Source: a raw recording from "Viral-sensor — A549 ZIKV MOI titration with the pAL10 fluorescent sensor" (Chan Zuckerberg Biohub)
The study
Live A549 human lung adenocarcinoma cells carrying the fluorescent Zika-virus sensor pAL10 were filmed on a Dragonfly confocal, in one uninfected well and wells given Zika virus at MOI 0.2, 1 or 5 (16 fields per condition).

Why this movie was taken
It is one field of the MOI 5 well (04) in a routine titration series, not chosen for its content, so it may be uneventful; other fields of this well may overlap it. Left: sensor fluorescence (white, GFP readout). Right: label-free phase of the same field, one plane. From general knowledge, not the record, such sensors are anchored in the endoplasmic reticulum and move into the nucleus once cut by the viral protease. 100 frames, 30 min apart, 0 to 49.5 h after the first frame; time since infection is not recorded. 0.412 µm per pixel, each panel about 211 µm wide. Fluorescence is a projection that may not span the full cell depth, reduced in size, with gamma 0.7 and fixed contrast; the brightest parts can saturate. Bleaching, drift and focus are uncorrected.

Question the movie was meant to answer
Does the distribution or brightness of the sensor, or the cells' appearance, change over time in a well given virus at MOI 5, and if so when and in which cells?

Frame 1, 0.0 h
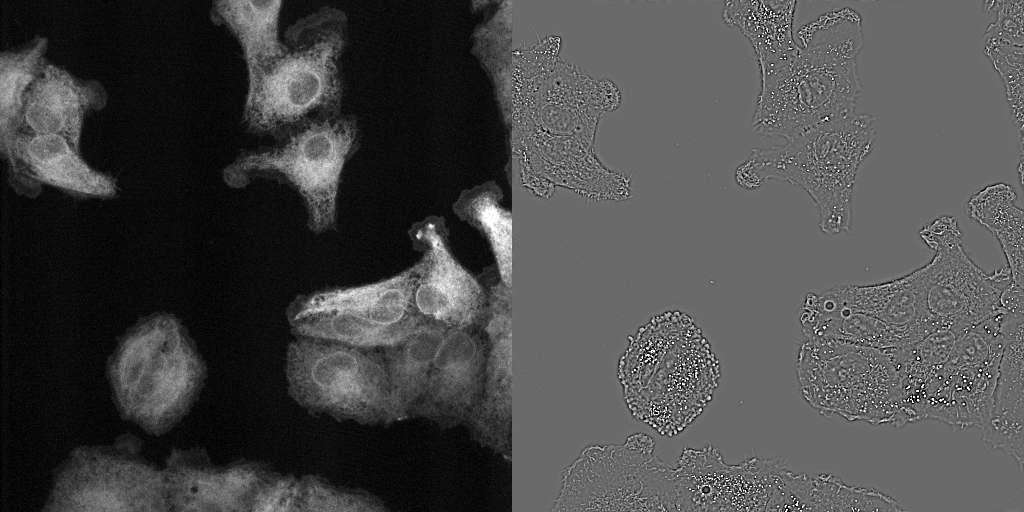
These A549 cells carry a Zika sensor that probably reports viral protease activity. In general, flaviviruses translate their RNA into a polyprotein at the endoplasmic reticulum (ER), and the viral NS2B-NS3 protease cuts it on the cytosolic face. Sensors of this type sit in the same membrane, so cleavage would free the GFP part to enter the nucleus. The experiment asks whether, when and in which cells that happens at MOI 5, a dose at which most cells should receive virus.

For now the sensor looks uncut. It fills a lacy network that thins toward the cell edges and is continuous with a sharp rim around each clear nucleus, as expected because the outer nuclear membrane is part of the ER. The nuclear interiors are dimmer than the surrounding ER; their residual haze may be ER above and below, or a little free sensor. Cells differ in brightness, probably from unequal expression, so each is best judged against its own start.

The cells look healthy: subconfluent, spread and attached, with thin ruffled lamellipodia that the ER barely enters. One isolated cell is compact and granular, and a few clustered cells hold refractile droplets or vesicles, but neither feature alone indicates infection. Virus may already be inside, since time since infection is unknown.

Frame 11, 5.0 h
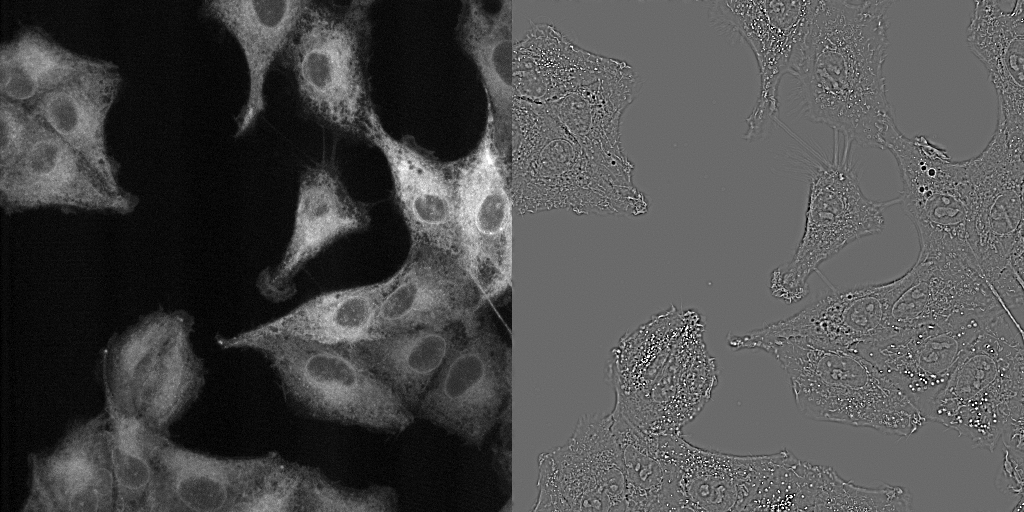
The cells are mainly crawling and changing partners, and the sensor still looks uncut. In every cell whose nucleus can be made out, the nucleus stays dimmer than the surrounding ER and keeps its bright rim. The nuclei were especially dark at 1.0 h and hazier again by 1.5 h, a reversal better explained by the optical plane than by protease activity.

One bright cell in the right-hand cluster pushes out a narrow arm, with ER following behind its tip, and by 3.5 h it has met the cell above. Meanwhile the small cell below that partner pulls away, and by 5.0 h it hangs on thin tethers, probably retraction fibres, while a ruffled lamellipodium leads at its opposite end. The granular, formerly isolated cell stays compact until it touches the lower sheet between 4.0 and 5.0 h. It showed two nuclear shadows at 1.0 h, so it may be binucleate, or two daughters.

Such active motility and adhesion argue against cytopathic damage so far, but cannot exclude early infection.

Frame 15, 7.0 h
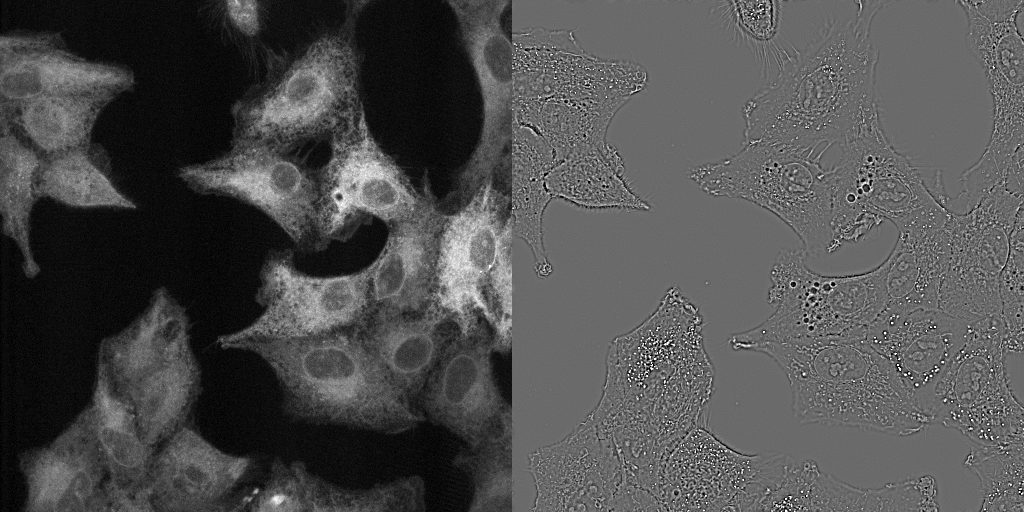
The cells keep rearranging their contacts, with no sustained sign of sensor cleavage. The small cell that had pulled away reverses course: by 5.5 h its old leading lamellipodium has gone and another spreads from its upper flank. By 6.5-7.0 h it has rejoined its neighbours and points outward from them. Such a rapid switch probably reflects Rac-driven actin assembly moving to another edge.

The bright cell beside it ruffles into the gap, while large round vesicles, dark where they exclude the sensor, gather behind the ruffle. Similar vesicles accumulate in the lower cell as its new lamellipodium spreads. Macropinosomes fit this placement; Zika-induced ER vacuoles are possible, but some vesicles were there from the start.

The elongated cell at the upper edge narrows, then by 7.0 h is compact and fringed with retraction fibres; mitotic rounding, simple retraction or early death could explain this.

The bright cell's nucleus hazes over at 5.5 h but is darker again at 6.0 h, so this was probably focus, not protease activity.

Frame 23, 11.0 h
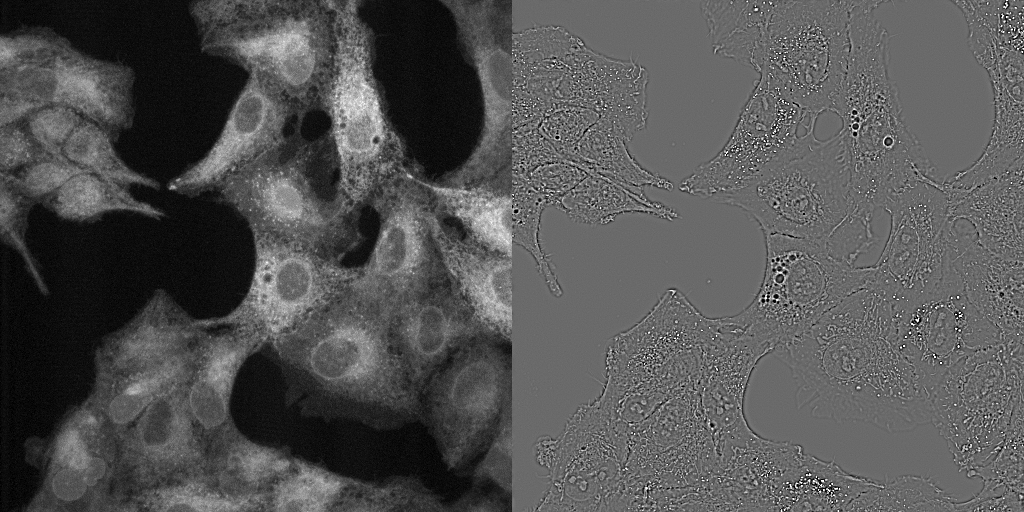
The first credible sign of sensor cleavage appears in one cell: the formerly spiky neighbour to the left of the bright vesicle-bearing cell. Its nucleus is darker than the perinuclear ER at 8.5 h, comparable at 9.0-9.5 h, and a smooth, filled oval brighter than its cytoplasm at 10.5 h, remaining so at 11.0 h. Neighbouring nuclei are especially dark at 10.5 h, which argues against a shared focus shift. The surrounding ER also looks dimmer and more punctate, as expected if protease were freeing GFP to enter the nucleus, though the cell is also spreading thin. Persistence will be the test.

Other cells still proliferate. In the left cluster, one cell rounds at 7.5 h and another at 9.5 h, each followed by a pair of smaller cells, so probably two divisions. The compact upper-edge cell respreads from 7.5 h with a single visible nucleus, favouring retraction over death or mitosis. The lower vesicle-bearing cell bridges to the lower-left sheet by 8.5 h, so widespread cytopathic damage is not evident.

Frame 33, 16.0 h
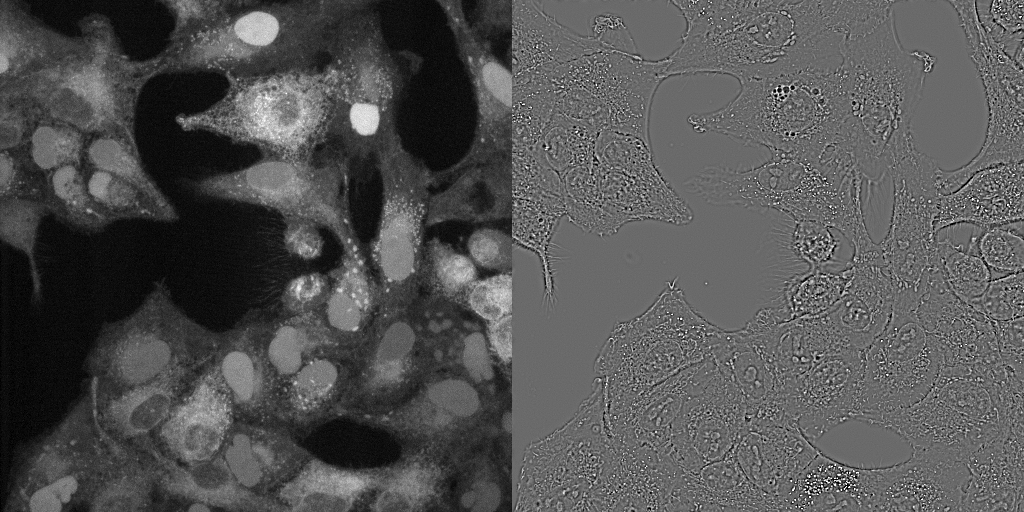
Sensor cleavage now spreads cell by cell. The first positive cell passes the persistence test: from 12.0 to 16.0 h its nucleus grows brighter and more compact while the surrounding ER lattice fades to scattered puncta, as expected if GFP moves from membrane to nucleus. The broad cell above it, now at the upper edge, follows with a filled nucleus by about 12.5 h. The formerly compact, elongated cell is slower, its nucleus only reaching ER brightness at 16.0 h. By then many nuclei in the lower sheet outshine their cytoplasm.

The lower vesicle-bearing cell shows the pace: its nucleus is darker than the ER at 12.5 h, comparable at 13.5 h and a filled oval by 14.5 h. The upper vesicle-bearing cell still has a dark, rimmed nucleus in intact ER at 16.0 h. This mixture rules out a field-wide focus or exposure change and probably reflects differing infection timing or protease levels; uninfected cells would be needed to attribute it to virus.

Cleavage does not immediately stop division. By 16.0 h two small round cells with retraction fibres replace the lower vesicle-bearing cell, probably its daughters. Other cells round at 12.5 h in the lower sheet, at 13.5 h beside the lower gap and at 15.0 h at the right, each followed by two smaller cells.

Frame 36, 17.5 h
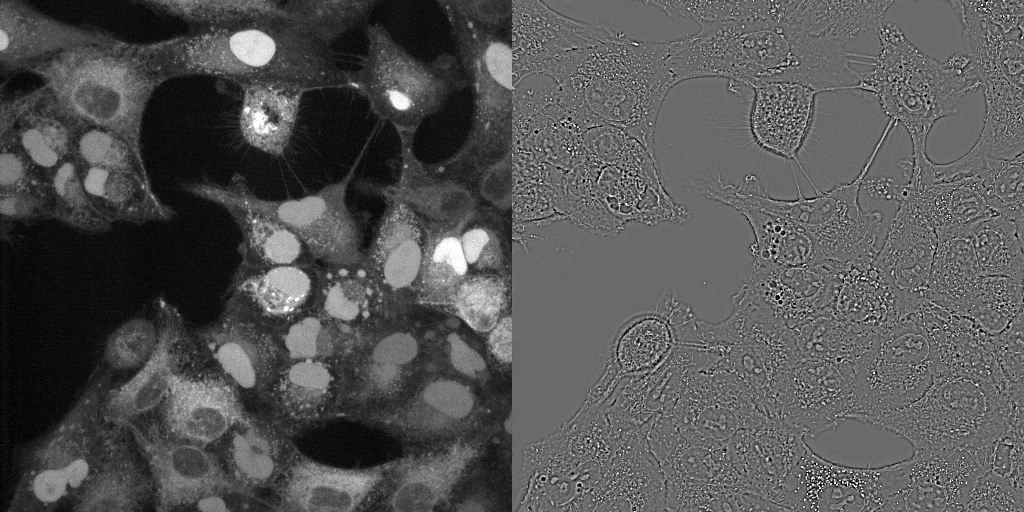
Cleaved sensor now appears to survive cell division. The two daughters of the lower vesicle-bearing cell respread with nuclei only about as bright as the surrounding ER at 16.5 h, then clearly brighter at 17.0-17.5 h. Freed GFP probably dispersed when the nuclear envelope broke down and was drawn back into the reforming nuclei. A cell pair in the right-hand cluster also gains intense nuclear signal as its cytoplasm dims.

The upper vesicle-bearing cell, whose nucleus was still dark and rimmed at 16.5 h, collapses within half an hour of 17.0 h into a compact body on retraction fibres. An irregular sensor-free patch inside may be condensed chromosomes at mitosis, but early death is possible. A lower-sheet cell also rounds. To the upper right, a cleaved cell retracts while its bright nucleus shrinks sharply after 16.5 h, possibly early pyknosis.

Several positive nuclei are indented beside hazy perinuclear regions. Flavivirus replication compartments can deform nuclei this way, but the sensor cannot identify them. Cells with dark, rimmed nuclei remain in both sheets.

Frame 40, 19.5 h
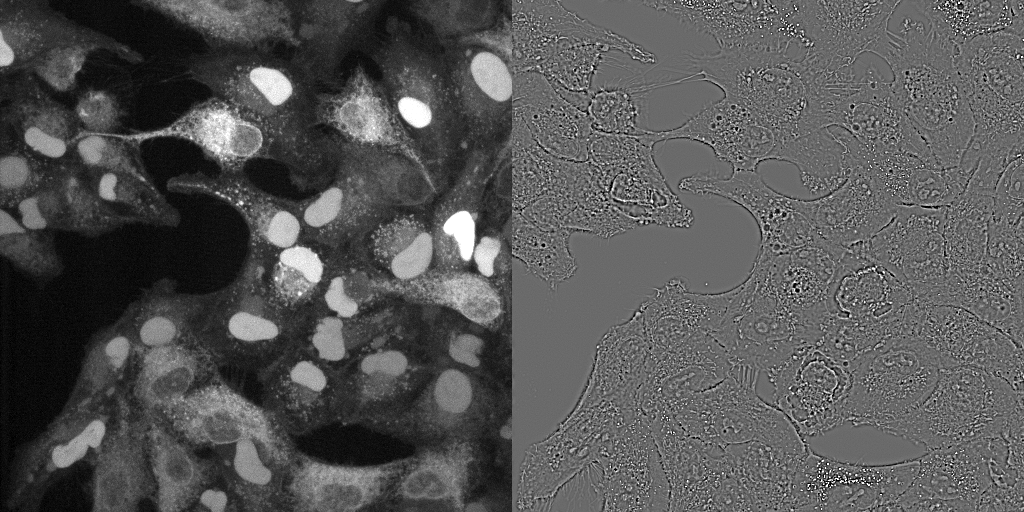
Division carries on while the cleaved sensor keeps accumulating. The upper vesicle-bearing cell was in mitosis, not dying: by 18.0 h it has become two elongated daughters. These crawl apart, and by 19.0 h both have dark, rimmed nuclei in bright, lacy ER. Their sensor therefore looks largely uncut, so rebuilding a nucleus does not by itself concentrate GFP there. The lower-sheet cell that rounded also splits by 18.0 h, but its daughters have filled nuclei by 18.5 h, probably because freed GFP was re-imported. The uncut upper-left cell seems to divide as well: its nucleus turns mottled at 19.0 h, as in prophase, and by 19.5 h two compact bodies with retraction fibres lie in its place.

The upper-right cell weakens the pyknosis suggestion, since it respreads and its nucleus regains a smooth, larger oval by 19.5 h.

In several positive cells, perinuclear bodies press further into the nucleus. The lower bright nucleus of the central pair becomes a cap over granular cytoplasm, and its right-hand neighbour gains a sharp phase boundary around its hazy zone. Zika-remodelled ER is a plausible cause, though unproven here: in other work, flavivirus replication compartments grow, merge and converge beside the nucleus (PMC10754076).

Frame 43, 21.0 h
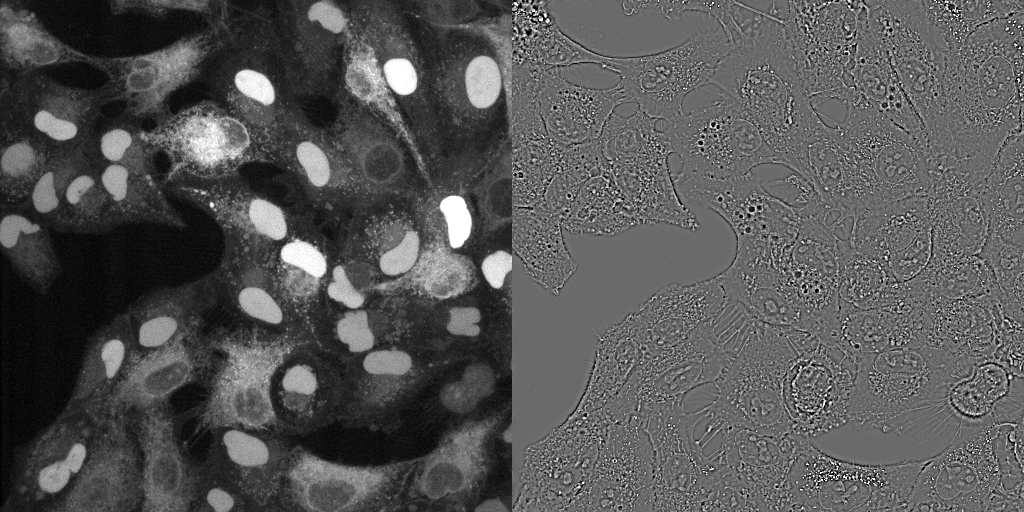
The cells keep dividing despite active cleavage, and one now shows directly how freed GFP passes through mitosis. A cleaved cell at the right of the lower sheet has a filled nucleus until 20.0 h; by 20.5 h the signal has spread through the retracting cell, and by 21.0 h it is a pinched, two-lobed body on retraction fibres. Nuclear envelope breakdown probably released the GFP, supporting the earlier explanation.

The two upper-left bodies prove to be daughters of an uncut cell: by 20.0 h there are two spreading cells, and by 21.0 h both have dark, rimmed nuclei, one folded, in lacy ER. Like the daughters of the upper vesicle-bearing cell, they divided without gaining nuclear GFP. Several lower-sheet cells also still look uncut, so these cells may be uninfected or simply later.

The sharp phase boundary in the central cell fades although its nucleus stays indented, so it partly depends on focus or cell height. Another encloses a compact perinuclear body in a cleaved cell lower down. A cluster of bleb-like spheres, some faintly GFP-filled, enters the upper-left corner from 20.0 h. This is probably a dying cell and would be the first death here, but it lies mostly out of view, so whether its sensor had been cut is unknown.

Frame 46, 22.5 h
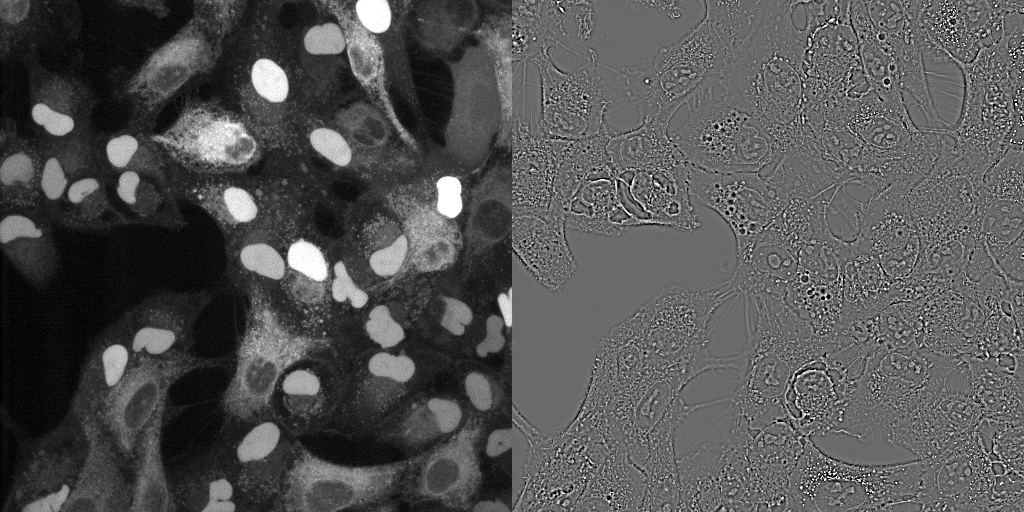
Cleaved sensor again passes through mitosis, and a second cell probably enters it. The two-lobed cell in the lower sheet separates by 21.5 h into daughters with hazy nuclei, which brighten by 22.5 h above their cytoplasm, supporting re-import of freed GFP as nuclear envelopes reform. At the upper right, a cleaved cell's oval nucleus becomes rounder and dimmer by 22.0 h. By 22.5 h its GFP is spread evenly through a retracting body that leaves retraction fibres across the gap. Envelope breakdown at mitotic entry fits best; pathological nuclear rupture would look similar so far, and the appearance of daughters would decide.

In the left cluster, two adjacent cleaved cells show sharp phase boundaries around perinuclear bodies from 21.5 h, with sensor-poor zones beside indented nuclei. One such body was already outlined there between 17.5 and 19.5 h and blurred at 20.0-20.5 h, so these boundaries come and go while the nuclear indentation persists. They resemble the persistent body lower down, whose nucleus remains a cap. Virus-remodelled ER or large vacuoles could cause this.

The bright vesicle-bearing cell and its elongated neighbour above still look uncut.

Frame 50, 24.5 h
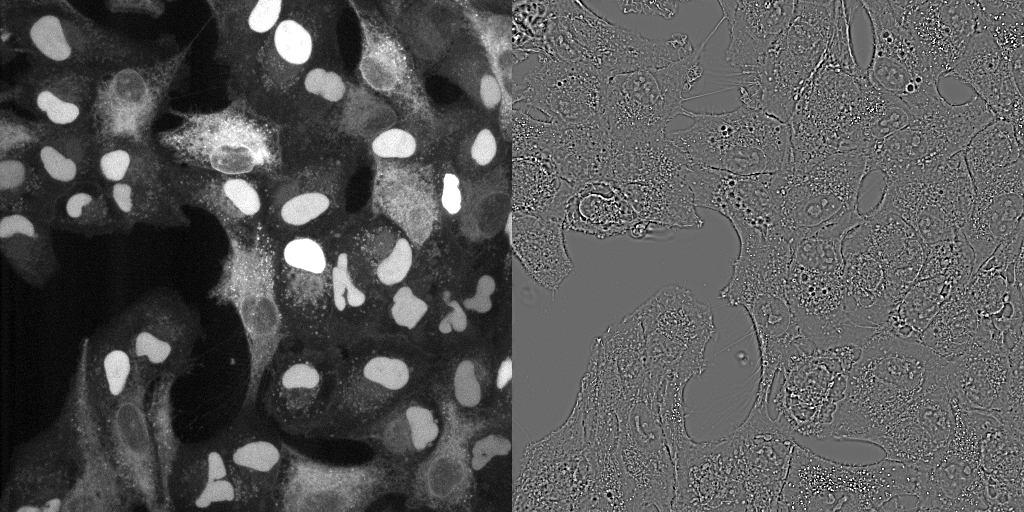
The retracting upper-right cell was dividing, which rules out pathological nuclear rupture. Still one body at 23.0 h, it has become two compact cells with diffuse GFP by 23.5 h. Faint nuclei appear at 24.0 h, and by 24.5 h both are bright ovals in dim cytoplasm. Freed GFP is thus reconcentrated within about an hour, most likely by import into the reformed nuclei.

The holdouts give no lasting sign of cleavage. The elongated cell above the bright vesicle-bearing one, the vesicle-bearing cell itself and the bright cell low in the right-hand cluster all gain hazier nuclei together at 24.0 h. By 24.5 h the first two are darker again, and all three keep their rims and their ER lattice. Such a shared, reversible haze fits a small change in the optical plane better than protease activity, which in this field has filled nuclei smoothly while the ER dimmed; the right-hand cell, slowest to clear, remains least certain.

Established positives deform further: a notched nucleus at the right thins into irregular lobes, and the central forked nucleus splits more deeply. Pressure from remodelled ER is plausible. One of the left cluster's two sharp phase boundaries fades, so these can be transient.

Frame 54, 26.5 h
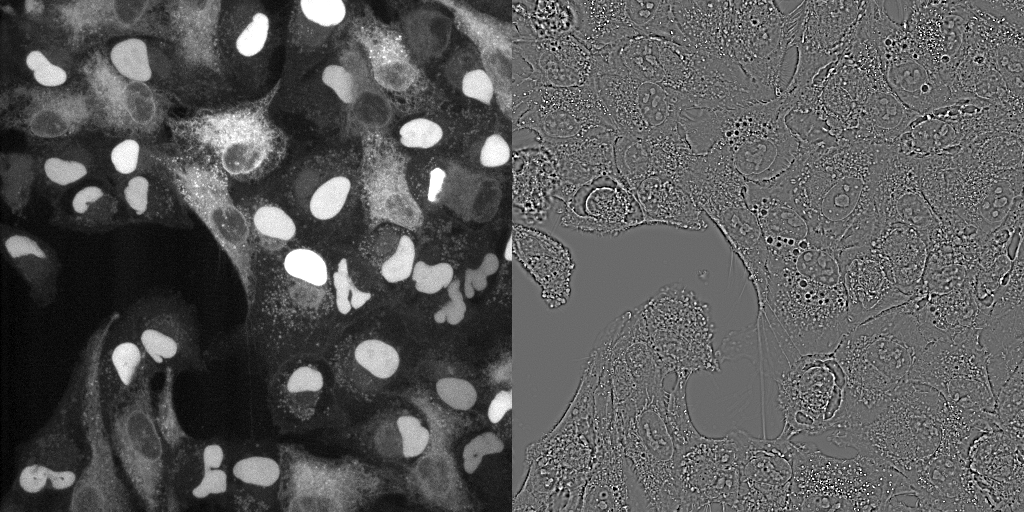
Sensor cleavage is stable in the converted cells but has not reached the holdouts. The bright vesicle-bearing cell and several other uncut cells have dark, rimmed nuclei in lacy ER at 25.5 and 26.5 h. Some are hazier at 26.0 h, again without lasting filling, which points to focus rather than protease activity. These cells may be uninfected or have too little protease.

Uncut cells remain motile: the one bordering the gap pulls in its tail and crawls up to the vesicle-bearing cell, leaving long retraction fibres anchored below.

A cleaved cell at the left edge probably enters mitosis. Its filled nucleus empties between 24.5 and 25.0 h as GFP spreads evenly through the cell, which then rounds up by 26.0 h and stays round at 26.5 h without blebbing. Envelope breakdown released GFP in the same way in earlier divisions, so this fits better than early death.

Other positive cells look increasingly abnormal. The small, intense nucleus at the right narrows and turns angular, possibly early pyknosis, though its cell shows no clear blebbing. A left-cluster cell pulls away and becomes compact and granular. The left cluster's perinuclear body is again sharply ringed beside a curved nucleus, consistent with remodelled ER or a vacuole.

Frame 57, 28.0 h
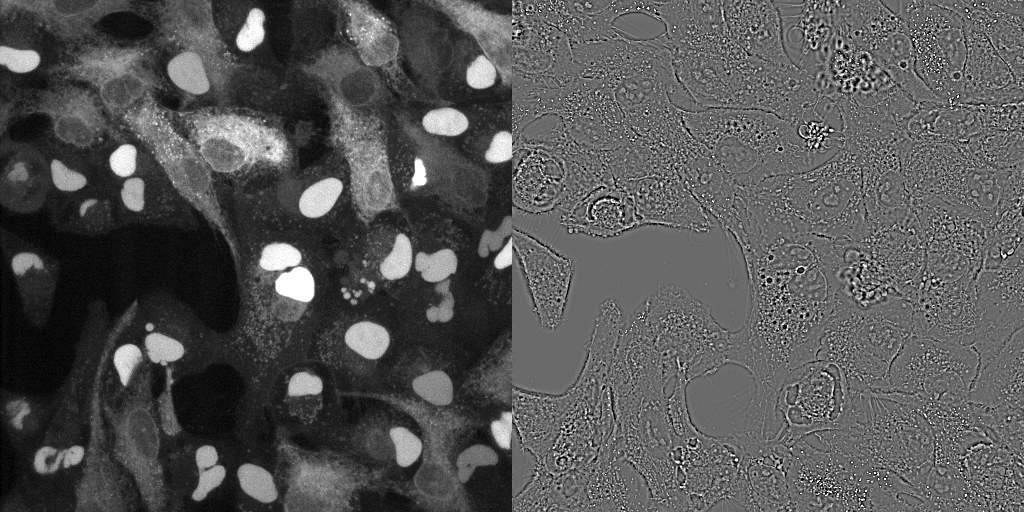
Sensor-cleaved cells now begin to die in full view. The central cell with the forked nucleus keeps that shape through 27.0 h, becomes more ragged at 27.5 h and by 28.0 h has broken into small, round, GFP-filled bodies while its surface turns into a cluster of blebs. This fits apoptosis, probably caspase-driven nuclear fragmentation and cortical contraction, and does not resemble the earlier divisions. Its earlier lobing may therefore have preceded death, though remodelled ER could still have contributed.

A cleaved cell near the upper edge contracts by 27.0 h and blebs strongly from 27.5 h. Its nuclear GFP disappears within half an hour, leaving only faint haze, so it may have leaked through a ruptured membrane, though lifting out of the imaged depth is possible.

The left-edge cell behaves differently. At 27.5-28.0 h GFP regathers into one irregular, lobed nucleus inside a still-round body, so it seems to leave mitosis after about 2.5-3 h without a visible daughter, though the frame edge could hide one.

The two daughters of the lower vesicle-bearing cell come together, their intense nuclei touching by 28.0 h. The angular nucleus at the right varies in imaged size from frame to frame, so pyknosis remains unproven. The uncut vesicle-bearing cell and its neighbours keep dark, rimmed nuclei and crawl, so damage is selective.

